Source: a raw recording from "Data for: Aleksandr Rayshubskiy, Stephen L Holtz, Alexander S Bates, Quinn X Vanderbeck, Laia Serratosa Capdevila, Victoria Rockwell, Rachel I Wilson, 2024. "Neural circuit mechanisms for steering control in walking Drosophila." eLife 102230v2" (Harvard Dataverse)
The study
The authors investigate neural circuits for steering in walking Drosophila. This deposit holds 177 two-photon trials of the central complex from four experimental and four control flies. File labels suggest GCaMP6f in E-PG compass neurons, with pump puffs (presumably ATP) meant to activate P-EN1 neurons through the ATP-gated channel P2X2; controls lack the P-EN1 driver. All of this is inferred.

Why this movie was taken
It is one of the control trials, a living fly inferred to be tethered on a ball. No puff is logged, so puff times are unknown. Top: green is channel 1 (inferred GCaMP6f, brighter when calcium rises), magenta the red detector (source unknown). Bottom: green dF/F of the same field, black-red-yellow-white for 0 to 2.6, relative to each pixel's 20th percentile. 250 frames, 0.2421 s apart, 0 to 60.5 s. Each frame averages 3 volumes of 16 planes (nominal 6 µm step), so depths overlap. Smoothed, not motion corrected: brain movement can also change dF/F, and dim areas may show noise. Neuropil (possibly the ellipsoid body seen obliquely), orientation and scale are not given; walking is not shown.

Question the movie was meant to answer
Where in the field does the calcium signal change, and how does it vary over the minute, in a control fly without the P-EN1 driver?

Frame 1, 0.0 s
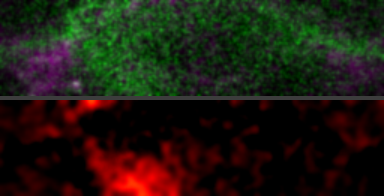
The compass neurons (E-PG cells, inferred from the file labels) hold the fly's sense of heading as local activity. Each E-PG samples one wedge of the ring-shaped ellipsoid body and sends its axon to the protocerebral bridge and the gall. In other work, recurrent excitation and broad inhibition confine activity to a single "bump", which visual input anchors to landmarks. P-EN1 neurons receive E-PG input in the bridge and project back to the ring with an angular offset, so when one side is more active as the fly turns, they push the bump around. The experiment tests that push by exciting P-EN1 through P2X2. This control lacks the P-EN1 driver, so a puff should not recruit those cells, and bump movement should reflect the fly's own turning, visual input, network drift or non-specific effects of the puff.

Calcium is already unevenly distributed. GCaMP fills a broad arch, probably the ellipsoid body seen obliquely, but dF/F is high mainly in one sector on one side of the midline, with a smaller raised patch at the opposite margin of the same side; most of the rest is near baseline. This fits a localized bump, with the second patch possibly another depth of the tilted ring, though one frame cannot exclude brain movement.

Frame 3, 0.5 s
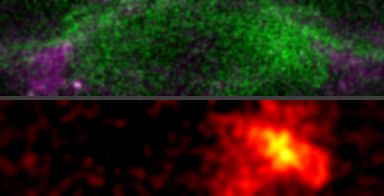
The compass activity has crossed the midline within half a second. The E-PG sector that was active falls to near baseline while a sector on the opposite side rises to a much higher dF/F, so the network still holds one dominant bump at a new angle. Midway, both sides are weakly active, with patchy calcium linking them along the near margin. This could be a fast sweep around that part of the ring, blurred by volume averaging and GCaMP kinetics, or a jump in which one peak fades as another grows.

The patch at the far margin fades along with the old sector, consistent with both belonging to the same bump. Red-channel landmarks stay almost in place, so brain movement is an unlikely cause.

A rapid turn, relayed by the fly's own P-EN neurons, is the likeliest driver, with broad inhibition silencing the old sector. In other work bump amplitude rises with movement, which could explain the stronger peak, but walking and puff timing are unknown here.

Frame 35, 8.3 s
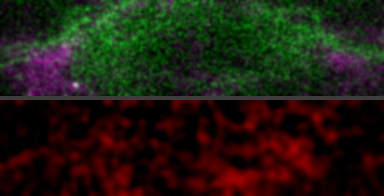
The compass network holds its angle while its activity strengthens and fades, until the bump probably slips toward the near margin at the end. The E-PG sector that took over at 0.5 s peaks at 0.7 s (dF/F about 2.2), stays near 2 until 1.7 s, drops to about 0.8 by 3.4 s, then recovers at 4.1 s (about 1.5) and more weakly at 7.0 s (about 1). The later recovery leans toward the far margin, but no rival peak forms, so the heading estimate probably changes little while the drive to it varies.

In other work, E-PG peaks grow with turning speed (PMC5440168), so bouts of movement with little net turning could produce these swings; a steady visual cue or recurrent excitation could restore the same angle. Walking is not shown, so this is a guess. The landmarks shift slightly between about 5.5 and 7 s, so brain movement may add to the far-margin signal then.

From 7.8 to 8.3 s the lateral sector fades and weak calcium (about 0.7) appears at the near margin, on both sides but strongest on the same side of the midline. It is close to noise, but it persists over several frames, so the bump has probably started to move there.

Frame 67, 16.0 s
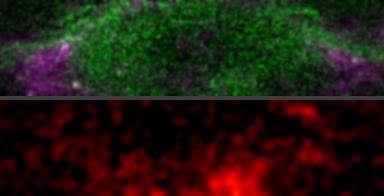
The compass bump keeps returning to its lateral sector between weak spells, then swings from the far margin to the near margin on the same side of the midline. E-PGs in the lateral sector recover strongly at 9.0 s (dF/F about 1.9), then more weakly at 10.2 and 11.9 s (about 1). In between, at 9.7 and 10.7–11.2 s, faint calcium lies along the near margin on both sides. After a lull from about 12.3 to 14.3 s, activity grows at 14.8 s and peaks at 15.3 s (about 1.7) as a band reaching the far margin, while the opposite side stays near baseline, as expected for a single bump under broad inhibition. It collapses by 15.8 s, and by 16.0 s a patch (about 1) lies at the near margin, closer to the midline, with a smaller one at the far margin.

The fly may be making small turns back and forth, moving the bump between neighbouring wedges, with dips when the drive weakens. The step from the far-leaning band to the near margin takes only about 0.7 s, so it could be a quick turn or a handover between peaks.

Labelled fibres at the shoulder on that side brighten with the near-margin patch while the landmarks stay within a fraction of a pixel, so brain movement is an unlikely cause; the small far-margin patch is probably signal in those fibres.

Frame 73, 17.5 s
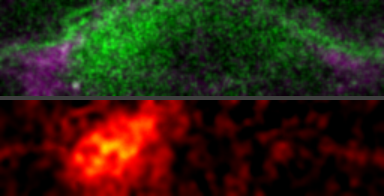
The compass bump moves back across the midline over about 1.5 s, into the side that was active at 0.0 s. From 16.3 to 16.5 s, E-PGs at the near margin are weakly active on both sides. The old patch then fades by 16.8–17.0 s, while the new one peaks at the margin at 17.0 s, spreads away from it at 17.3 s and fills a broad lateral sector at 17.5 s (dF/F about 1.5).

This ordered path favours travel around the near arc of the ring, although the midline step could still be a handover between peaks. The fly's own turning, relayed through P-EN neurons, is the likeliest driver; puff effects remain untestable.

The sequence also suggests that some earlier weak phases were the bump passing partly outside the field. Thin labelled fibres at the arch's shoulders brighten first on the old side and then on the new one, each with the near-margin activity beside them. The landmarks stay nearly fixed and raw GCaMP brightens broadly within the new sector, so calcium in those fibres is a likelier explanation than movement.

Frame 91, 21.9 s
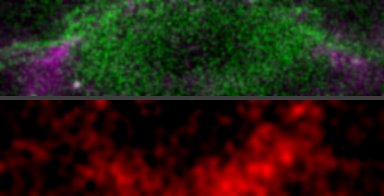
The compass bump swings one way around the ring, comes back, and then crosses the midline along the near arc. By 18.2 s the active E-PGs lie mainly along the far margin, close to the midline, and at 18.5 s they reach the interval's highest dF/F, near the 2.6 ceiling. By 19.0 s activity spans that region and the lateral sector (above 2), and by 19.7 s it is weaker and nearer the opposite margin. It sags to about 0.9 at 20.4 s without leaving its place and recovers laterally at 21.1 s (about 1.5). At 21.6 s it contracts to the near margin beside the midline, and by 21.9 s a weak patch (about 0.9) lies mostly on the other side of that margin, running toward the lateral sector.

A turn followed by a reversal, relayed by the fly's own P-EN neurons, would explain this, with the amplitude swings perhaps reflecting changing movement. The step along the near margin from one side of the midline to the other favours travel along that arc over a handover.

The fibre bundle that leaves the ring beyond this shoulder brightens as the bump fills the far margin and lateral sector, while the landmarks stay still. This is probably calcium in labelled fibres, perhaps E-PG axons running toward the gall, more than brain movement.

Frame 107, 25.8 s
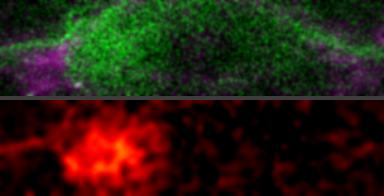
The compass bump finishes crossing the midline, wavers between the two sides, then returns to the side that was active at 17.5 s. The weak E-PG activity at 21.9 s does look like a bump in transit: by 22.1–22.4 s a band (dF/F about 1.1) fills the new side from the near margin to the lateral sector. It breaks into patches at 22.6 s and reforms between the far margin and lateral sector by 23.1 s (about 1.2).

At 23.6 s that band has dimmed while an equally weak patch (about 0.8) sits in the opposite lateral sector, but by 24.1 s the first side has won back the activity (about 1.1). A rival peak thus nearly took over, as competition through broad inhibition would allow. At 24.5 s calcium is near baseline, with faint traces at the near margin. By 24.8–25.0 s E-PGs across the midline are active at the near margin, and by 25.8 s activity fills their lateral sector (about 1.3), much as at 17.0–17.5 s. A turn and reversal through the near arc would fit, but the gap leaves room for a handover, or for passage outside the sampled planes.

Raw GCaMP brightens throughout the new sector while the landmark spot barely shifts, so this is probably neural activity. The fibre bundle beyond the shoulder brightens in place at 25.8 s, so it probably carries calcium signal too.

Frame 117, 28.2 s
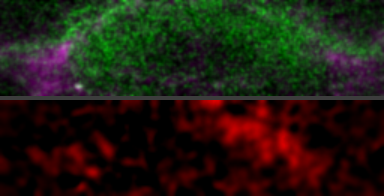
The compass bump first strengthens in place, then swings back across the midline. E-PGs in the lateral sector hold their angle from 25.8 to 27.2 s and peak at 26.5 s (dF/F about 1.9), consistent with stronger drive at a steady heading. At 27.5 s the active region contracts toward the near margin, while weak calcium appears just across the midline on the same margin. By 27.7 s both sides are weak, and by 28.2 s a band runs from the other side's lateral sector to its far margin (about 0.8), much as at 23.1 s.

This order supports travel through the near arc, probably a quick turn relayed by the fly's own P-EN neurons. The overlap at 27.5–27.7 s could still be a handover, with broad inhibition and calcium clearance extinguishing the old peak.

The fibre bundle beyond the shoulder dims as the bump leaves, as expected if it carries calcium from the same neurons. The landmark spot barely moves sideways, but a depth change could still alter the new band's strength.

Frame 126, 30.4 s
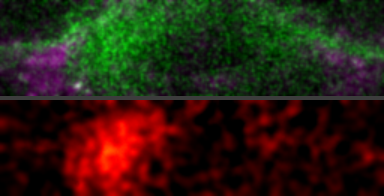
The compass bump strengthens on the side it had just reached, then switches back across the midline. From 28.2 to 28.9 s, E-PGs between the lateral sector and far margin hold roughly one angle while dF/F rises from about 0.8 to 1.3, so the weak band at 28.2 s was probably a bump being established. By 29.2 s it has broadened along the far margin toward the midline. At 29.6 s only weak patches remain on both sides. By 30.1 s the opposite side is active from the near margin into its lateral sector, and by 30.4 s that activity extends toward the far margin (about 1.4).

This crossing fits smooth travel less well than those near 17 and 28 s, because the old bump spreads toward the far margin but the new one appears near the other. A handover is plausible: in other ring-attractor work, a growing peak can suppress an old one through broad inhibition. A fast reversal through the near arc, missed between these frames, remains possible. The landmark spot barely shifts while raw GCaMP brightens throughout the new sector, favouring neural activity.

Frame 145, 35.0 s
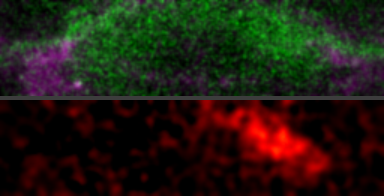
The compass bump holds roughly one angle for about 3 s while its strength fluctuates, then drifts toward the near margin and switches across the midline. E-PG activity in the lateral sector drops from about 1.2 at 30.4 s to a weak, broad patch at 30.6 s, with a faint trace along the far arc on both sides. It stays between about 0.7 and 1 until 34 s, faintest near 32.8 s and strongest at 33.5 s. No lasting rival peak forms, so drive to the bump probably varies while the heading estimate stays nearly fixed, as in the earlier amplitude swings.

By 34.3–34.5 s the active E-PGs lie nearer the near margin. At 34.7 s two weak patches (about 0.7) coexist, the fading one on that side and a new one in the opposite lateral sector, with no activity on the near margin between them. By 35.0 s the old side is near baseline, and a band runs from the other side's lateral sector to its far margin (about 1.1), much as at 23.1 and 28.2 s. The drift before the crossing suggests a turn, probably relayed by the fly's own P-EN neurons, but the two coexisting peaks fit a handover at least as well as smooth travel. The landmark spot barely moves, and raw GCaMP brightens in the new sector, favouring neural activity.

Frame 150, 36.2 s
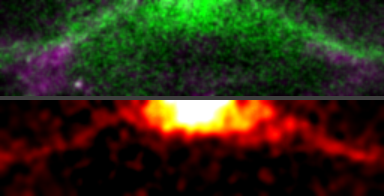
The compass bump slides along the far arc of the ring to the midline and becomes the strongest activity so far. E-PG activity first grows in the lateral sector, with a weaker focus appearing at the far margin near the midline by 35.2 s. By 35.7 s the two are joined as comparable peaks. At 36.0 s the midline focus dominates and exceeds the 2.6 ceiling, and by 36.2 s it has widened across the midline while the lateral sector fades. The linked, stepwise shift favours travel through neighbouring wedges, though the two foci also allow a partial handover.

A turn relayed by the fly's own P-EN neurons could move the bump, with faster turning raising its amplitude, since E-PG peaks grow with turning speed in other work (PMC5440168); a puff effect cannot be tested. The far arc is evidently also a crossing route.

The fibre bundles beyond both shoulders brighten as the peak grows, but they and the landmarks stay in place, so the fibres probably share the calcium rise and sideways brain movement is unlikely to have made the peak. The field edge cuts it off.

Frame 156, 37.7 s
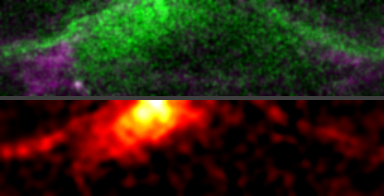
The compass bump carries on past the midline in the direction it was already moving, completing a crossing along the far arc. E-PG activity is strongest and widest at 36.4 s, above the 2.6 ceiling. The trailing flank then falls to near baseline by 37.7 s, while the main focus shifts to the new side and a weaker front (about 1) spreads into its lateral sector. The focus shifts mostly by 36.9 s, then creeps. Because one continuous patch shifts and no separate peak appears, travel through neighbouring wedges now looks likelier than the partial handover I left open.

A sustained turn, relayed by the fly's own P-EN neurons, would fit, with activity weakening if movement slowed. GCaMP decay probably makes the trailing flank linger.

Saturation lasting several frames argues against a one-frame artefact. The fibre bundle on the new side is brightest at 37.4 s, after the bump has shifted there, while the one on the old side has already dimmed. Together with the steady landmarks, this fits calcium in labelled fibres better than brain movement.

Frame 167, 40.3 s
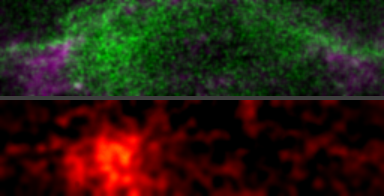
The compass bump holds its angle and strengthens again, then moves on around the ring in the direction it took before the pause. E-PG activity at the far margin, just past the midline, slackens slightly at 38.1 s and then exceeds the 2.6 ceiling again from 38.4 to 39.1 s, without a rival peak. It halves between 39.4 and 39.6 s, when a weak arm also trails back along the far arc. By 39.8–40.1 s activity is a broad band centred in the lateral sector (about 1.4), and by 40.3 s a compact patch (about 1.1) has formed there, extending toward the near margin.

The fly probably paused its net turning while drive to the bump rose, then resumed the turn, with its own P-EN neurons passing activity to the next wedges. The fast fall at the far margin is plausible for silenced E-PGs with clearing calcium.

The fibre bundle beyond this side's shoulder brightens and dims with the peak without moving, and the landmarks stay still. It probably carries the same neural signal, though a small depth shift cannot be excluded.

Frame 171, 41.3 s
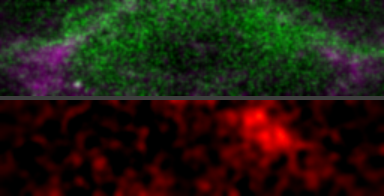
The compass activity moves on to the near margin, then passes to the other side of the midline within half a second. From 40.3 to 40.8 s the E-PG peak slides from the lateral sector to the near margin, continuing its earlier direction. By 40.8 s a weak second focus sits across the midline, between the lateral sector and far margin. At 41.1 s both are weak, and by 41.3 s the second has sharpened to about 0.9 as the old peak fades.

The two peaks overlap, and the near margin on the new side never clearly lights up, so a handover fits this crossing better than smooth travel, as it did at 34.7 s. Calcium clearance could prolong the overlap, however, and a fast sweep could be blurred. If both were sweeps, the bump has circled nearly the whole ring since 35.0 s, probably tracking a sustained turn.

Raw GCaMP brightens in the new sector and the landmarks stay still, favouring neural activity. The brief rim signal at the old side's shoulder comes with near-margin activity there, so it probably arises in labelled fibres.

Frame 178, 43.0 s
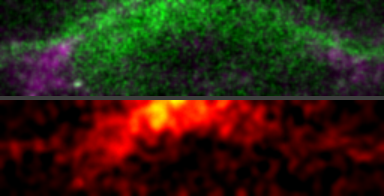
The compass bump weakens briefly, then strengthens and sweeps along the far arc across the midline. E-PG activity between the lateral sector and far margin holds roughly its place while fading to about 0.7 by 41.8 s. By 42.3 s it forms a continuous band reaching the midline. The peak approaches the 2.6 ceiling at 42.5 and 42.8 s as a front spreads onto the other side, and by 43.0 s the focus (about 1.8) lies past the midline, with activity entering the lateral sector and the trailing flank fading.

This repeats the 36.0–37.7 s crossing in the same direction. I favoured a handover at 41.3 s, but a fast sweep now looks likelier: the bump would then have circled the ring in about 6.5 s, including its pause. A sustained turn, relayed by the fly's own P-EN neurons, would fit, with movement probably raising the amplitude. Raw GCaMP brightening follows the shift while the landmark spot barely moves. Faint rim signals still allow some depth motion, and the field edge clips the peak.

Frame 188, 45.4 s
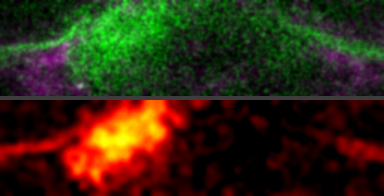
The compass bump completes its far-arc crossing, then settles between the far margin and lateral sector and surges there. E-PG activity past the midline clears between 43.0 and 43.7 s as the far-margin peak gives way to a band in the lateral sector, which reaches about 1.7 by 44.2 s. The band weakens slightly and leans back toward the far margin at 44.5–44.9 s. It then surges to the 2.6 ceiling at 45.2 s along its whole length, and by 45.4 s it has recentred laterally and already fallen to about 1.8, with the opposite side near baseline.

The turn has probably slowed or stopped. Recurrent excitation, perhaps with a visual cue, could hold the bump near this angle while broad inhibition silences the rest of the ring. The backward lean could be a small reversal relayed by the fly's own P-EN neurons, and the brief surge a burst of drive to the bump.

Raw GCaMP brightens throughout the sector, supporting neural activity. The fibre bundles beyond both shoulders brighten in place with the surge and the landmarks move by less than half a pixel, so brain movement probably contributes little.

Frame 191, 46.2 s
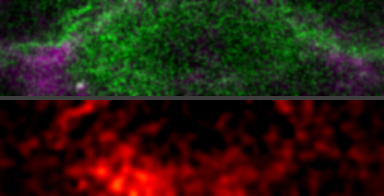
The compass bump leaves its pause and moves on around the ring toward the near margin, in the same direction as its recent far-arc crossing. E-PG activity falls from about 1.8 to 1.5 by 45.7 s as its centre slips from the lateral sector toward that margin. The far-margin flank clears first. By 46.2 s only a patch at the near margin remains (about 1.1), with weak calcium (about 0.5) trailing along that margin across the midline.

The turn has probably resumed, with the fly's own P-EN neurons exciting the next wedges while inhibition and calcium clearance empty those behind. This repeats the slide at 40.3–40.8 s. This time, though, the near margin on the other side is faintly active, which favours travel along the near arc, although the crossing is not complete.

The bundle beyond this side's shoulder dims with the lateral peak while fibres along the arch's rim brighten as the near margin becomes active. The landmarks barely move, so these are more likely fibres serving different parts of the ring than signs of a depth shift.

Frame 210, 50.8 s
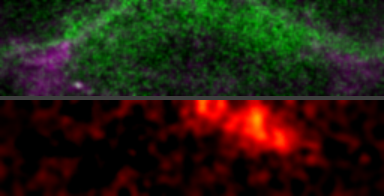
The compass bump runs on around the ring past both midline crossings, wanders on the side it came from, then switches sides again. A patch remains at the near margin beside the midline at 46.4 s, and by 46.9 s E-PGs across the midline are weakly active between the lateral sector and far margin (about 0.8). At 47.4 s faint activity lies along the far margin on both sides, and by 47.6 s a band runs from the original side's far margin into its lateral sector (about 1.1). This order favours continued travel around the ring over a reversal, with the bump very weak as it passed.

The peak then moves laterally by 48.4 s, returns to the far margin at 49.6–49.8 s with the interval's highest dF/F (about 1.9), stretches to the near margin by 50.1 s and contracts there at 50.3 s (about 1.2). Back-and-forth turns relayed by the fly's own P-EN neurons would fit. The landmarks shift slightly at 47.5–48.5 s, so brain movement may contribute to the lateral lean then.

At 50.5 s activity appears at the opposite far margin and strengthens there by 50.8 s (about 1.4). As at 41.3 s, the near margin on the new side stays dark, so a handover is as likely as a fast sweep.

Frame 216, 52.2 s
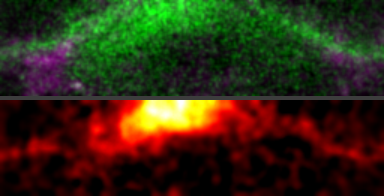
The compass bump crosses the midline in a strong far-arc sweep, in the same direction as at 36.0–37.7 s and 42.5–43.0 s and the faint crossing near 47.4 s. From 50.8 to 51.5 s the E-PG band on the starting side nearly holds its place: it weakens at 51.0 s, then recovers as its midline end strengthens. The sweep then speeds up. By 51.8 s a weak front reaches past the midline, by 52.0 s the midline focus reaches the 2.6 ceiling, and by 52.2 s it lies across the midline while the trailing flank fades.

The continuous patch with a leading front favours travel through neighbouring wedges, probably during a fast turn relayed by the fly's own P-EN neurons. That this happens without the P-EN1 driver shows such sweeps need no P2X2 activation of those cells.

The strongest peaks recur near this far margin. A low local baseline does not explain them, because resting GCaMP there is as high as in the lateral sectors or higher than in one of them, and the raw rise is also the largest. The fibre bundles at both shoulders brighten in place as the peak grows and the landmarks stay put, so depth motion is a weak explanation too.

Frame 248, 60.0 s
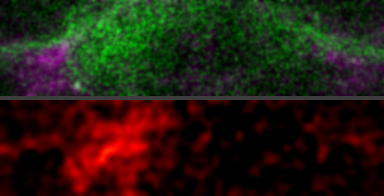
The compass bump stops near the midline after its fast crossing, then swings into the lateral sector, back, and in again. E-PG activity stays at the far margin from 52.2 to 57.1 s, falling to about 1.1 at 54.7 s before returning above 2 by 55.4 s and to the 2.6 ceiling from 56.4 s in nearly the same place, as in the 37.7–38.9 s pause. It stretches sideways at 57.3 s and peaks in the lateral sector at 57.8 s (about 2.3), leans back to the far margin at 58.6–59.0 s (about 2.4), then moves laterally once more. By 60.0 s only a weak, broad patch remains there (about 1). The opposite side stays near baseline.

The fly probably stopped turning, then made a small turn, a reversal and another turn, relayed by its own P-EN neurons, with recurrent excitation holding the angle during the pause while drive varied.

The fibre bundle beyond this side's shoulder brightens with the bump, most when it leans into the lateral sector, and the landmarks stay still. The final fall is therefore probably a real loss of activity, though a small depth shift cannot be excluded. This control's bump thus roams widely and varies strongly without the P-EN1 driver.

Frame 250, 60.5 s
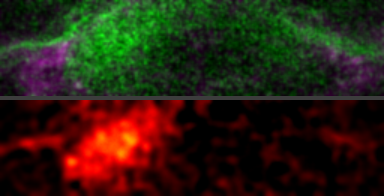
The compass bump strengthens in place, so the weak patch at 60.0 s was a dip in amplitude and not the end of its activity. The same lateral E-PG sector rises from about 1.0 to 1.2 by 60.3 s and about 1.4 by 60.5 s. It becomes more compact while the opposite side stays near baseline, so the heading estimate probably changes little as drive to the bump recovers. Renewed walking could supply that drive, with recurrent excitation and broad inhibition sharpening the peak, but neither is shown.

Raw GCaMP brightens across the sector and the landmarks stay in place, favouring neural activity. The fibre bundle beyond this shoulder brightens too, without moving, as expected if it carries calcium from the same neurons.

Over the minute, this control's E-PG activity usually forms one dominant bump that pauses, fluctuates in strength and repeatedly crosses the midline. Any claimed P-EN1 effect must therefore exceed this spontaneous roaming, ideally measured against puff times and the fly's turning.

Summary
E-PG compass neurons represent heading as a local bump of activity in a ring. In other work, recurrent excitation and broad inhibition maintain the bump, visual input anchors it, and P-EN neurons shift it as the fly turns (PMC5440168). This control lacks the P-EN1 driver, yet its activity usually formed one dominant bump that moved widely.

The bump crossed the midline by 0.5 s, then largely kept to one side to 16 s with fluctuating strength, including recoveries at 9.0 and 15.3 s. From about 16 to 34 s it swung back and forth, crossing mostly along the near arc (16–17.5, 21.6–22.1, 27.5–28.2 s). From 34.5 to 52.5 s its positions followed one another in a single direction, through about three and a half circuits of the ring if the quick switches from the near margin count as travel. It swept strongly across the far arc at 36.0–37.7, 42.5–43.0 and 51.8–52.2 s, with dF/F near or above the 2.6 ceiling, and faintly at 47.4 s. It paused at the far margin at 37.7–39.1 and 52.2–57.1 s, then moved into a lateral sector, weakened at 60.0 s and recovered by 60.5 s. The fly's own turning is the likeliest driver, but walking is not shown.

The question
The movie answers this partly. It shows clearly that calcium changes in localized sectors on both sides of the midline and at the near and far margins, usually in one sector at a time. The frames at 0.0, 36.2 and 45.4 s show distinct positions, and 23.6 and 34.7 s show two weak peaks together. Strength varies from near baseline (24.5 s) to above the ceiling (36.4 s), sometimes with little change of angle (30.4–33.5, 60.0–60.5 s).

It cannot show what moves the bump, or whether puffs had any effect. The landmarks stay within about a pixel, so sideways movement explains little of this, but small depth shifts cannot be excluded. Several near-margin switches (34.7, 41.1, 50.5 s) could be handovers.

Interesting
1. The far-arc crossings share a direction and the three strong ones have the highest peaks. Low resting GCaMP is not the reason, since it is not low there and the raw rise is also largest. In two other unpuffed trials of this fly the strongest peaks mostly fall near the same far margin, so that part of the ring may simply report more strongly; a turning bias with movement raising E-PG gain is the alternative. The pattern is fairly certain; its cause is not. Ball tracking and a calcium-independent label in the same cells would separate these.

2. The bump often faded and returned near the same angle (0.5–7.0, 30.4–33.5, 54.7–56.1 s). The network may retain heading when drive falls, or a visual cue may restore it. I am moderately sure of the pattern. Recording in darkness, with motion correction and walking speed, would test this.

3. Thin bundles beyond the shoulders brighten with far-margin and lateral activity, by roughly half or more, while keeping their place and width. Active labelled fibres, perhaps E-PG axons toward the gall, now look likelier than brain movement. Confidence is moderate, since depth shifts and scattered light remain possible; separated planes and a calcium-insensitive marker in the same cells would decide.

